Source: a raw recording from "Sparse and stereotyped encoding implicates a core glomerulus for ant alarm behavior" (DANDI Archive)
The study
The authors image odour-evoked calcium in the antennal lobe, the first smell centre, of living clonal raider ants (Ooceraea biroi). They ask how alarm pheromones are represented across its glomeruli and how alike this is between individuals.

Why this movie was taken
It is one of many recordings in the unilateral alarm pheromone set; others give different alarm pheromones, general odorants or paraffin oil (negative control). It was not chosen for what it shows and may be uneventful. A worker 97-104 days into adulthood (ObirOrco-QF2, 15xQUAS-GCaMP6s, ie1-DsRed) received 3% 4-methyl-3-heptanol, an alarm pheromone, from 2.3 to 7.3 s. GCaMP6s in olfactory sensory neuron axons brightens as calcium rises. Right lobe; up lateral, right anterior, though the picture may be rotated or mirrored. Two-photon, 40 volumes, about 1.2 s apart, 0-47.18 s; 0.385 µm per pixel. Left: fluorescence, dim planes brightened. Right: largest dF/F among planes against the first two volumes, black 0% or less, white +150%; falls are not shown. Both project 8 of 33 planes (35-140 µm deep), so depth is lost. Sideways shifts were corrected; depth drift or movement can cause speckle, patches or bright edges, and bleaching was not corrected.

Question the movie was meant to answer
Does fluorescence change in the lobe around the odour pulse and, if so, where, when and for how long?

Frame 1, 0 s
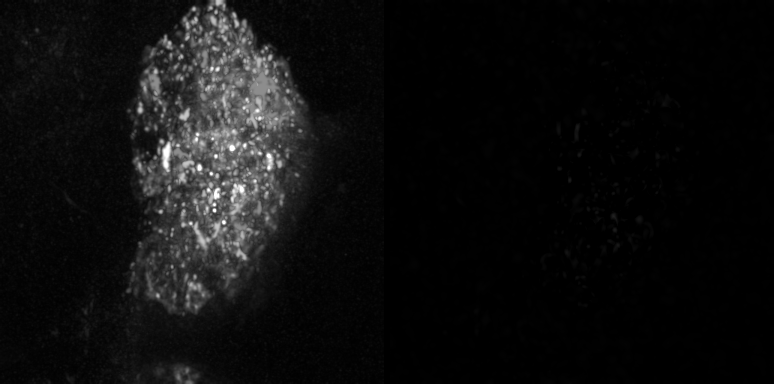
The antennal lobe at rest is filled with the axon endings of olfactory sensory neurons, whose cell bodies sit in the antenna. Orco is the co-receptor shared by the odorant receptors, and its promoter drives GCaMP6s here, so the signal comes from these incoming axons rather than from the local interneurons or projection neurons they contact. In insects generally, axons from neurons with the same receptor converge on one glomerulus, and clonal raider ants have around 500. An odour that opens receptor channels in the antenna makes those neurons fire. The spikes open calcium channels in the terminals, driving transmitter release and brightening GCaMP6s. The coming pulse of 4-methyl-3-heptanol asks which glomeruli an alarm pheromone recruits in this older worker, and for how long.

Before the odour, resting fluorescence already outlines the lobe, with dense bright puncta and short strands that are probably axon varicosities and fibre segments, although GCaMP aggregates could look similar. Stacked depths blur the borders between glomeruli. The brightest spots need not be the most active, since expression and axon density also set resting brightness. The change map is nearly empty, as expected because this volume is part of its own baseline; the faint scattered flecks have no glomerular shape and are probably noise or slight motion.

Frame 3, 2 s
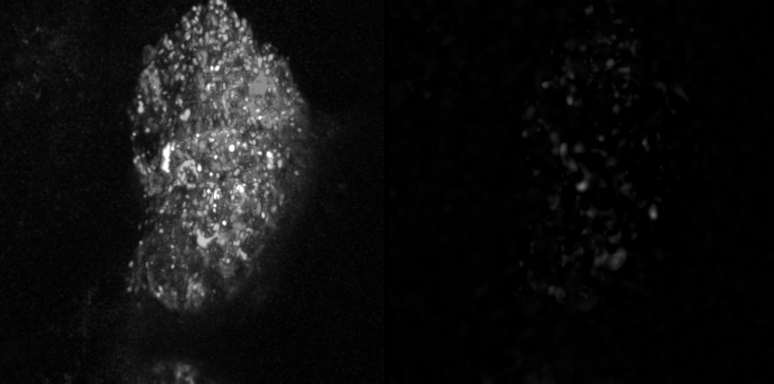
The sensory axons show no clear odour response yet; the lobe has probably moved slightly in depth. This volume begins about when the odour valve opens, and vapour must still reach the antenna and enter its sensilla before receptor neurons fire, so little evoked calcium is expected. The change map now has small, weak patches scattered through the whole lobe rather than a few filled glomeruli, and one at the lobe's edge was already present a volume earlier, before the odour.

The resting anatomy points the same way: a V-shaped strand in the lower half of the lobe first joins at its base, then loses much of one arm, while a ring-like profile emerges beside the brightest rod. Axons do not rebuild themselves in two seconds, so different slices of the same fibres are probably being sampled. An early response in some larger patches cannot be excluded; persistent, glomerulus-sized brightening during the pulse would support one.

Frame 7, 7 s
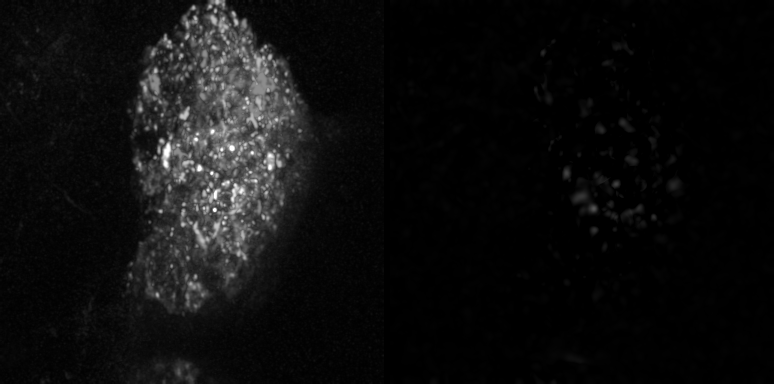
Sensory axons at one site on the lobe's anterior edge may be starting to respond just as the odour valve closes. A soft, rounded rise appears there at 7 s, about five seconds after the valve opened, and was absent through 6 s. The lobe probably jumps in depth at the same step: the ring beside the brightest rod disappears and the strand below regains its open V, much as at 0 s. Because that jump brings the tissue back toward the depth used as baseline, it should remove false rises there rather than create one. Slow vapour delivery could explain the lag, although edges remain sensitive to local movement.

Earlier in the pulse nothing is convincing. GCaMP6s should brighten within a volume or two of receptor neuron firing, and strongly driven axons should keep a glomerulus bright. Instead the scattered patches fade at 4 s, strengthen at 5 s and mostly change place by 7 s. A bar-shaped patch in the lower half of the lobe lasts only from 5 to 6 s, and its larger neighbour was already visible at 2 s. Rounded patches appearing in the middle of the lobe at 7 s could be recruited glomeruli or newly sampled tissue.

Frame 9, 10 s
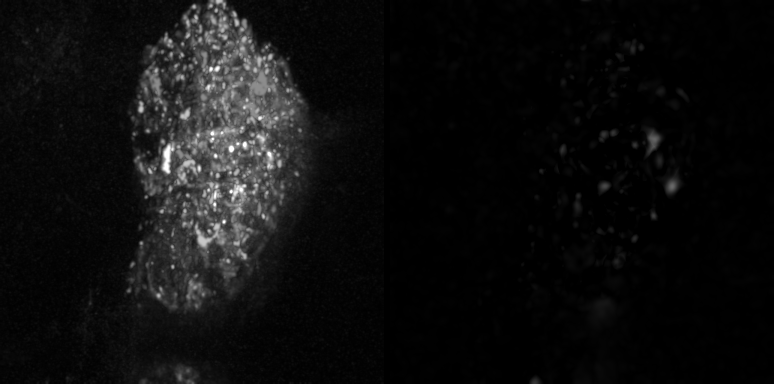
Sensory axons at two sites now probably carry the response to the alarm pheromone. The rise at the anterior edge roughly doubles at 8 s and grows again by 10 s. At 8 s the rest of the lobe matches its 0 s appearance more closely than at any time since the pulse began, so a depth shift explains this poorly. At the lobe's medial end, beyond the densest puncta, a second and more diffuse rounded glow, about 8 µm across, emerges at 8 s and strengthens at 10 s. Its blurred outline would suit a deep or sparsely labelled glomerulus. The two sites lie at opposite ends of the lower lobe yet start within a volume of each other, as expected from one vapour pulse reaching the antenna late.

A smaller patch between the edge and the middle of the lobe grows over the same volumes and could be a third, weaker site. Movement recurs between 8 and 10 s: the ring beside the brightest rod returns and the V-shaped strand joins again at its base. The mid-lobe patch present at 7 and 8 s is lost at that step, so it was probably sampling rather than activity. There is no lobe-wide response.

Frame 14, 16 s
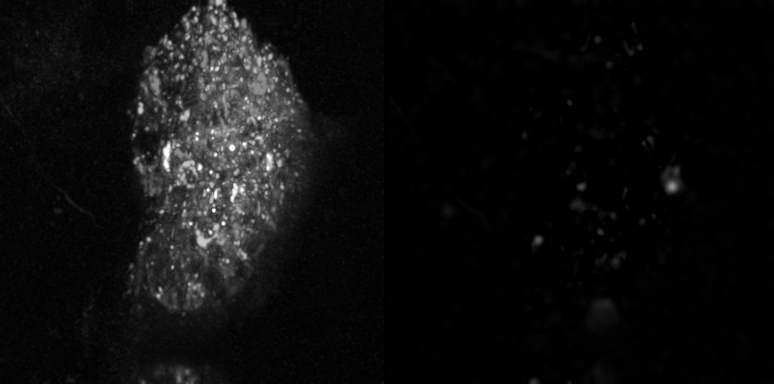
Sensory axons at two sites hold a raised signal through 16 s, almost nine seconds after the valve closed. The anterior-edge site reaches a plateau nearly half above its resting level with no clear decay, while the diffuse site at the lobe's medial end peaks at 12 s and is slightly weaker by 16 s. GCaMP6s usually fades within seconds once firing stops, so lingering odour probably keeps these neurons firing, or their terminals clear calcium slowly. In flies, some olfactory receptor axons also give prolonged calcium responses (PMC5960692).

The rest of the lobe flickers between positions: speckle floods the map at 11 and 13 s and largely clears at 12 and 15 s. Both sites survive these swings, and both are strong at 12 s, when the lobe closely matches its resting position, so neither jitter nor a steady drift explains them well. The edge site's smaller neighbour weakens at 12 s, recovers at 13 s and nearly vanishes by 16 s, so movement shapes it, perhaps on top of a brief rise. A small patch in the lower lobe, opposite the anterior edge, persists from 13 s, too late to tie confidently to the pulse.

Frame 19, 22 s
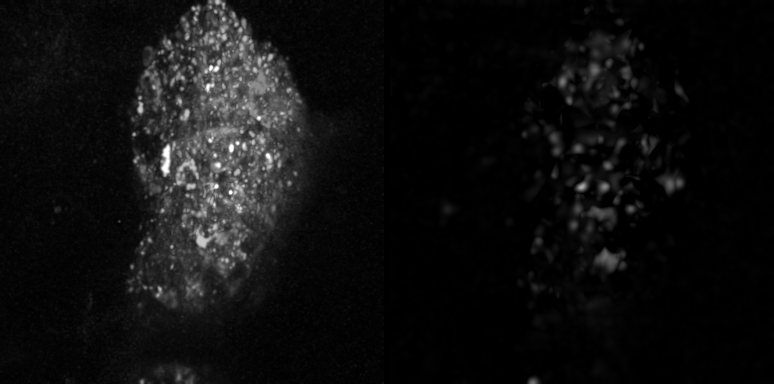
Sensory axons at the anterior-edge site keep most of their raised signal at 21 s, nearly 14 s after the valve closed, while the diffuse site at the medial end has fallen to about half its 12 s peak. Two sites fading at different rates fit two receptor classes, or two sets of terminals, that lose calcium at their own pace better than one shared movement. Lingering odour or slow calcium clearance could prolong both. The small lower-lobe patch weakens only slowly through 21 s, and a faint band becomes visible across the middle of the lobe.

At 22 s, rounded flecks appear across much of the lobe within one volume. This is probably another depth shift rather than a late wave of activity: bright puncta in the middle and lower lobe are replaced or rearranged at the same step. The edge patch dims by about a fifth and changes outline, as expected if part of a responding glomerulus slips out of the sampled planes. The small lower-lobe patch also weakens. A larger patch in the lower lobe appears at 19 s, is lost at 21 s and returns at 22 s, flickering like movement rather than sustained calcium.

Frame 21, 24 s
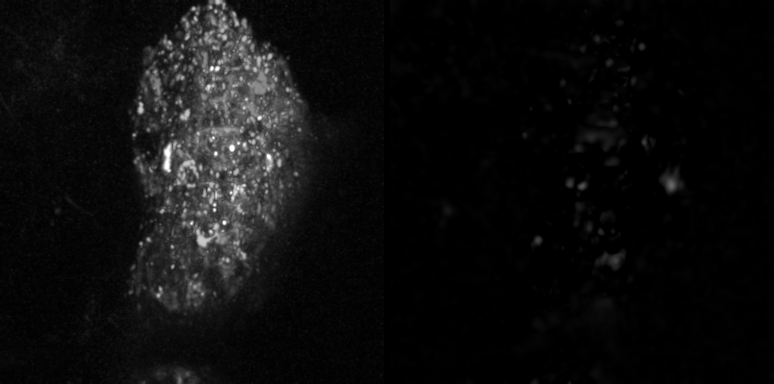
Sensory axons across the lobe do not sustain the apparent late brightening: the widespread flecks hold, or strengthen slightly, at 23 s, then mostly vanish together by 24 s. Calcium clearing from terminals would let GCaMP6s fade smoothly in place, and different glomeruli would be unlikely to switch off in one volume. Many bright puncta in the middle and lower lobe are replaced at the same step, so the tissue probably moved back toward its earlier depth.

The anterior-edge site behaves differently. It splits into two parts at 22 and 23 s but keeps most of its rise, and at 24 s it is a single compact patch again, somewhat weaker than at 21 s. That is what slowly falling calcium in one glomerulus should look like when tissue movement briefly shifts the slice through it. The diffuse medial-end site also remains faintly raised at 24 s, almost 17 s after the valve closed. The small lower-lobe patch reappears, while its larger neighbour weakens without disappearing, as expected for a rise that follows position.

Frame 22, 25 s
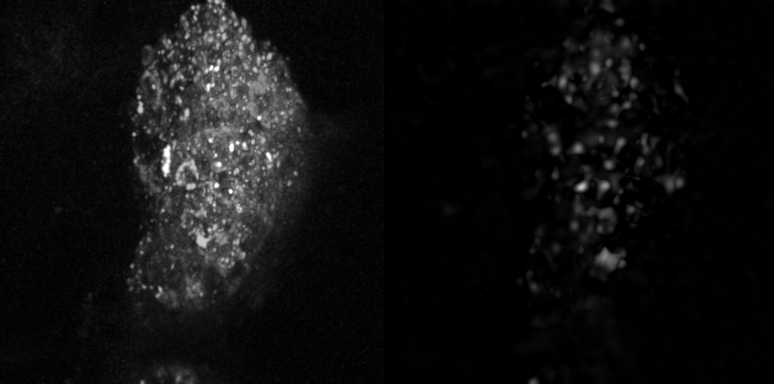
The sensory axons have probably been carried back to the depth sampled at 22 and 23 s, rather than firing in a new wave almost 18 s after the valve closed. Flecks return across the upper and middle lobe within one volume. At the same step the ring-like profile beside the brightest rod enlarges into an open arch, and many mid-lobe puncta are replaced.

The anterior-edge site dims by about a fifth and splits again, so the shift changes which part of it is sampled, yet it keeps well over half of its plateau. Its remaining rise therefore probably reports calcium that is still declining after the pulse. The small lower-lobe patch opposite it nearly disappears and is more sensitive to position. The larger lower-lobe patch brightens instead, as it did at 22 s, so it probably tracks position rather than activity. The medial-end glow is faint here and hard to separate from the surrounding flecks.

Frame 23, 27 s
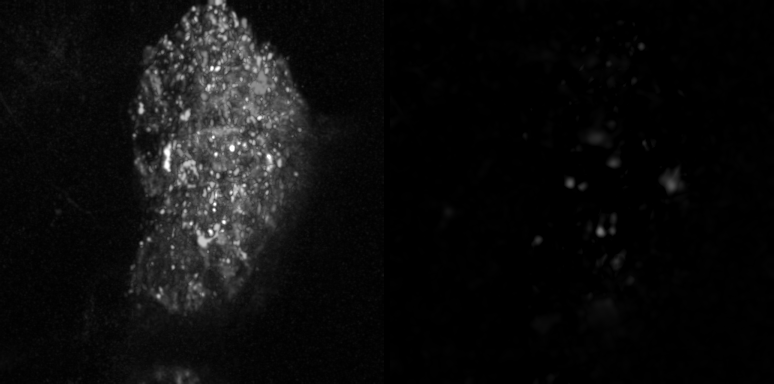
The sensory axons have probably returned close to their earlier depth, rather than ending a burst of activity together. Nearly all the flecks vanish within one volume, as they did at 24 s. The open arch beside the brightest rod shrinks back to a small, broken profile, and the V-shaped strand in the lower lobe regains its second arm. The larger lower-lobe patch almost disappears too, supporting a positional origin.

The anterior-edge site becomes one compact patch without brightening, and is now well below its plateau of 12 to 21 s. Each return to this depth finds it compact but weaker, which fits calcium falling slowly in one set of terminals almost 20 s after the valve closed. The diffuse medial-end glow is again faintly visible, lower than at 21 s. The small lower-lobe patch opposite the edge also returns weaker. The faint mid-lobe band persists; being late and elongated, it suits slow displacement better than odour. A few isolated bright puncta elsewhere are smaller than the filled glomerulus expected from a recruited receptor class.

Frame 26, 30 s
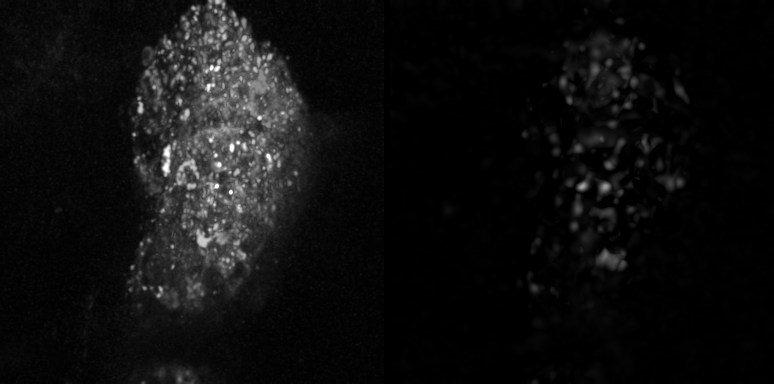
The sensory axons have probably been carried again toward the depth sampled at 22, 23 and 25 s, this time slowly enough to show a halfway state. The lobe barely changes from 27 to 28 s, flecks spread through its upper and middle parts at 29 s, and they multiply by 30 s. Meanwhile the broken profile beside the brightest rod opens into an arch and the V-shaped strand loses much of one arm. In the mid-lobe, one bright spot of a pair gives way to its neighbour and then a new one appears beside it, as expected if successive varicosities pass through the sampled planes.

The anterior-edge site fades gradually over these volumes, to about half its plateau by 29 to 30 s, and splits as the shift grows. Its slow fall contrasts with the abrupt flecks, so calcium from the pheromone response is probably still clearing there more than 22 s after the valve closed. The medial-end glow has almost gone. The small lower-lobe patch fades and the larger one returns. A living ant's brain can be displaced by gut, muscle or haemolymph movements, a possible cause not visible here.

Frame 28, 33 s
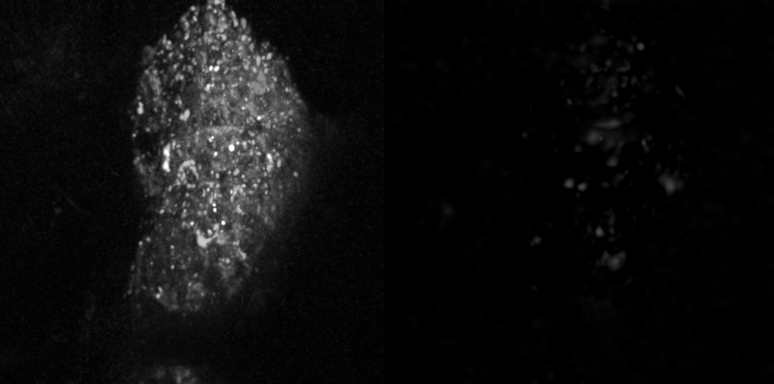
The sensory axons have probably moved partway back toward their earlier depth, after the displacement reached at 30 s held through 31 s. Flecks strengthen slightly across the upper lobe at 31 s, then most fade together by 33 s, too abruptly and too widely for calcium clearing separately from many glomeruli. The return looks less complete than at 27 s: the arch beside the brightest rod stays open and the larger lower-lobe patch weakens without vanishing. In the mid-lobe, the pair of bright spots gives way to different puncta nearby, consistent with other varicosities entering the sampled planes.

The anterior-edge site gathers into one compact patch, but its strength barely changes across this jump and is now under half of its plateau. Its outline depends on the slice, while its slow decline does not, which fits calcium left from the pheromone response almost 26 s after the valve closed. The small lower-lobe patch opposite it returns faintly. A faint mid-lobe band outlasts the flecks, but it lies along a curved boundary visible in the resting anatomy, where a small displacement could raise the signal.

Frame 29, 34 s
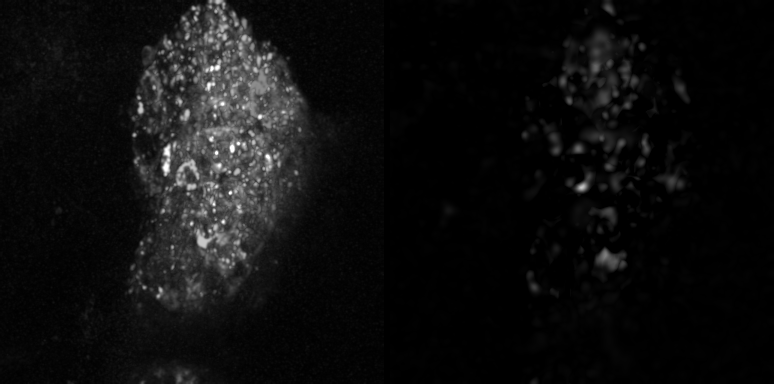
The sensory axons have probably been carried back toward the displaced depth they occupied at 30 and 31 s, since nearly 27 s after the valve closed a new odour-driven wave is unlikely. Flecks fill the upper and middle lobe within one volume while mid-lobe puncta are replaced. The arch beside the brightest rod becomes more complete, and the strongest rise is a crescent along one of its limbs. That match suggests the fibre profile itself has shifted in the sampled planes, rather than calcium filling a glomerulus.

The anterior-edge patch spreads in outline but hardly weakens at this step, so the residual response there is not created by the jump. By contrast, the small lower-lobe patch is lost and the larger one brightens, both following position. The narrow mid-lobe band along the curved boundary vanishes at this step and leaves only a faint haze, supporting displacement. A broader soft glow in the upper lobe is closer to glomerular size, but arriving with everything else makes it doubtful.

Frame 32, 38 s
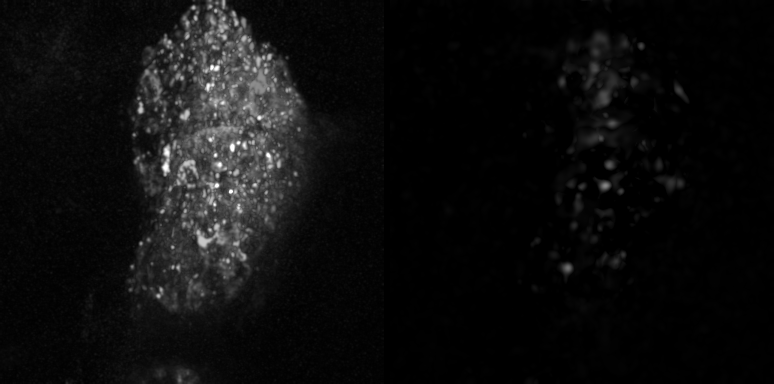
The sensory axons are probably being shuttled between two depths almost every volume, on top of a slower drift, rather than firing repeatedly. The arch beside the brightest rod narrows at 35 s, reopens at 36 s and narrows again by 38 s. The crescent along its limb and the larger lower-lobe patch weaken, return and weaken with it. GCaMP6s clearing from terminals would not let so many sites fall and recover together in this way.

Some changes do not follow the alternation. The curved mid-lobe boundary sharpens at 36 s and stays visible at 38 s, while a soft glow below it persists through both states. A new small, bright spot appears in the lower lobe at 36 s, about 16 µm from the small patch seen earlier on its posterior side; arriving in one volume and staying, it is probably a varicosity brought into the planes by the drift. The anterior-edge patch continues its gradual decline, to about a third of its plateau by 38 s, with only small changes between volumes. That fits the slow tail of the response to the pheromone 30 s after the valve closed.

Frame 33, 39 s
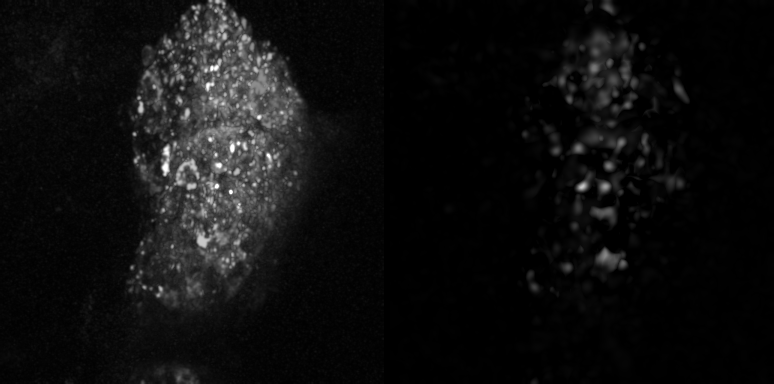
The sensory axons have probably been carried back to the displaced depth, continuing the alternation, rather than firing anew nearly 32 s after the valve closed. Flecks multiply through the upper and middle lobe within one volume. At the same step the arch beside the brightest rod broadens and the V-shaped strand in the lower lobe collapses into a compact blob. A second bright spot appears beside the persistent mid-lobe one, as at 30 s, which fits the same varicosities re-entering the sampled planes.

The larger lower-lobe patch strengthens again and the new small spot dims, both following position. A thin sliver farther along the anterior edge also brightens clearly with the shift, and its narrow shape along the lobe's outline suits a displaced border better than a filled glomerulus. The anterior-edge patch, in contrast, hardly changes from 38 s, as expected for a slowly fading response rather than a moving border. The soft glow below the curved mid-lobe boundary persists although the boundary itself blurs; its late timing does not link it to the pheromone pulse.

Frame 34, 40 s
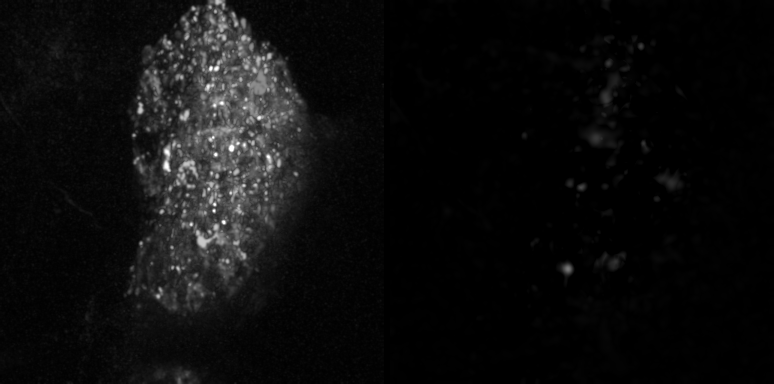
The sensory axons have probably been carried back toward their earlier depth, rather than falling silent together 33 s after the valve closed. Most flecks vanish within one volume as the V-shaped strand in the lower lobe regains its second arm, the arch beside the brightest rod becomes smaller and more broken, and the mid-lobe pair of bright spots is replaced by other puncta. A thin strand outside the lobe also reappears, as it did at 12, 15 and 16 s when the flecks had cleared.

The new small lower-lobe spot brightens and becomes compact, the larger patch weakens and the anterior-edge sliver nearly vanishes, all repeating their link to position. With the flecks gone, the anterior-edge patch is easier to see but weaker than when the lobe was last near this depth at 33 s, so it is still losing signal slowly. The soft glow below the curved mid-lobe boundary survives, though narrower. Slow drift or lasting calcium could explain it, but its timing does not point to the pheromone.

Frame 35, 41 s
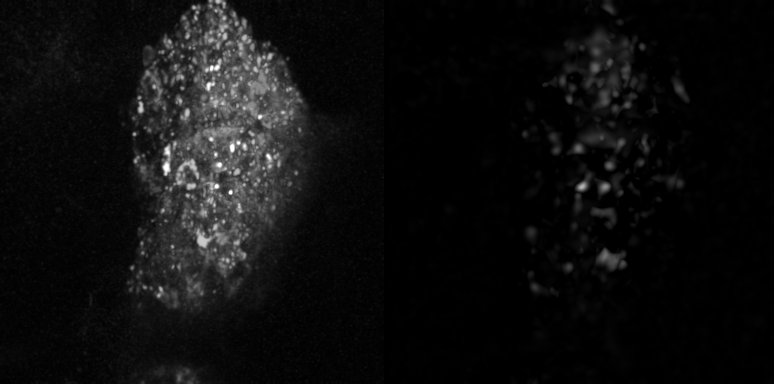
The sensory axons have probably been carried to the displaced depth once more, about 34 s after the valve closed, rather than firing together. Flecks fill the upper and middle lobe within one volume, while the arch beside the brightest rod broadens and the V-shaped strand in the lower lobe shrinks toward a compact blob. In the mid-lobe, one bright spot loses its neighbour on one side and gains another on the opposite side, as expected if different varicosities enter the sampled planes. The thin strand outside the lobe is lost at the same step.

The larger lower-lobe patch and the anterior-edge sliver strengthen, while the anterior-edge patch dims and splits and the small lower-lobe patch fades, all as in earlier displacements. The glow below the curved mid-lobe boundary again persists, but it changes from a compact centre to a broader, flatter band. Its shape therefore depends partly on position, although lasting calcium beneath cannot be excluded.

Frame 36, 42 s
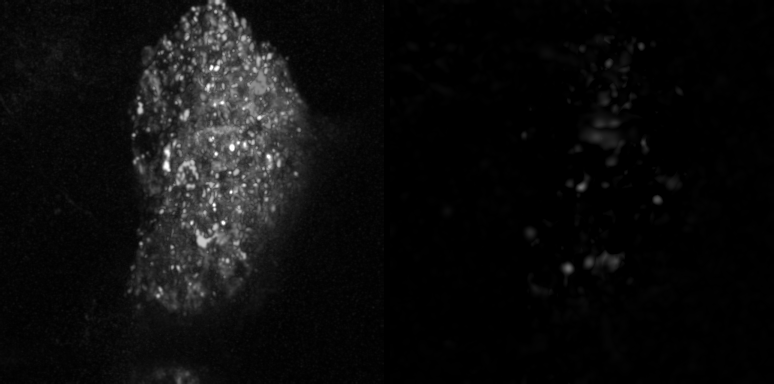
The sensory axons have probably been carried back toward their earlier depth, rather than falling silent together 35 s after the valve closed. Most flecks vanish within one volume as the arch beside the brightest rod narrows and breaks up, the V-shaped strand in the lower lobe regains its second arm, and the mid-lobe pair of bright spots is replaced by other puncta. The small lower-lobe spot becomes compact and bright again, while its larger neighbour and the anterior-edge sliver weaken, all as at 40 s.

The anterior-edge patch is now faint and spread, about a fifth of its plateau, even though the lobe is back near a depth where it was earlier compact. Its calcium has probably almost returned to rest. A small round spot appears beside it, closer in size to a varicosity than a filled glomerulus. The glow below the curved mid-lobe boundary persists, with two weaker spots now above the boundary and a dark gap between. Rises flanking a boundary fit local deformation, although slow calcium in neighbouring glomeruli remains possible. The glow and the new spot are not timed to the pheromone.

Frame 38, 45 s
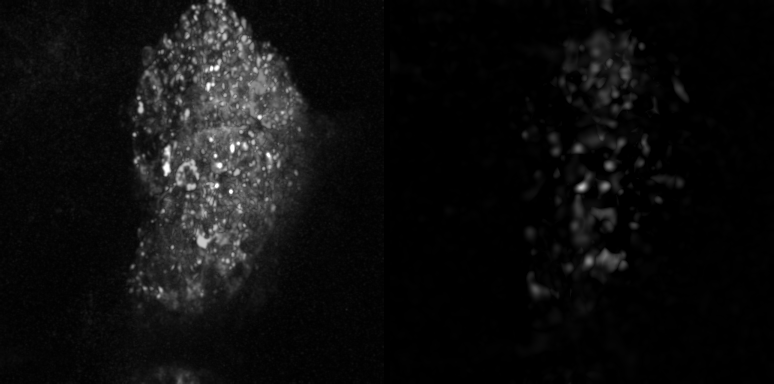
The sensory axons have probably been carried to the displaced depth again, in two steps, rather than firing almost 38 s after the valve closed. At 44 s the arch beside the brightest rod is still narrow, but elongated streaks appear between the mid-lobe and the V-shaped strand. By 45 s flecks fill the upper and middle lobe, the arch broadens and the V shrinks to a blob. Because planes are scanned in turn, tissue moving partway through a volume could alter some depths first, which may explain the early streaks. A hook-shaped rise beside them at 45 s suits shifted fibres or borders better than a filled glomerulus.

The larger lower-lobe patch and the anterior-edge sliver strengthen while the small lower-lobe patch fades, as before. The glow below the curved boundary holds at 44 s, then dims as the flecks arrive, so position affects its strength as well as its shape. That weakens the case for lasting calcium there.

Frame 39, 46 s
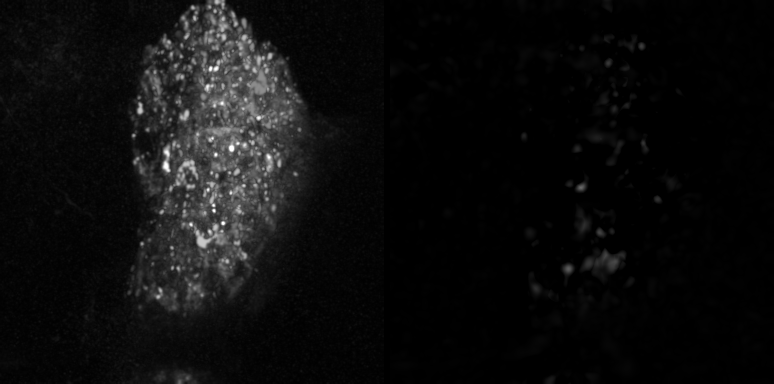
The sensory axons have probably been carried back toward their baseline depth, rather than falling silent together about 39 s after the valve closed. Most flecks vanish within one volume as the arch beside the brightest rod narrows and breaks up, the V-shaped strand in the lower lobe regains its second arm, and the thin strand outside the lobe reappears. The anterior-edge sliver nearly disappears and the small lower-lobe patch becomes compact again, while its larger neighbour only weakens.

The return looks incomplete: one mid-lobe spot and a streak above the V survive, while the hook beside that streak breaks into faint pieces with small round spots below. That break-up supports shifted fibres over a filled glomerulus. The glow below the curved boundary does not recover with baseline depth, so position alone does not set its strength. Slow deformation or fading calcium could contribute, but its timing still does not implicate the pheromone.

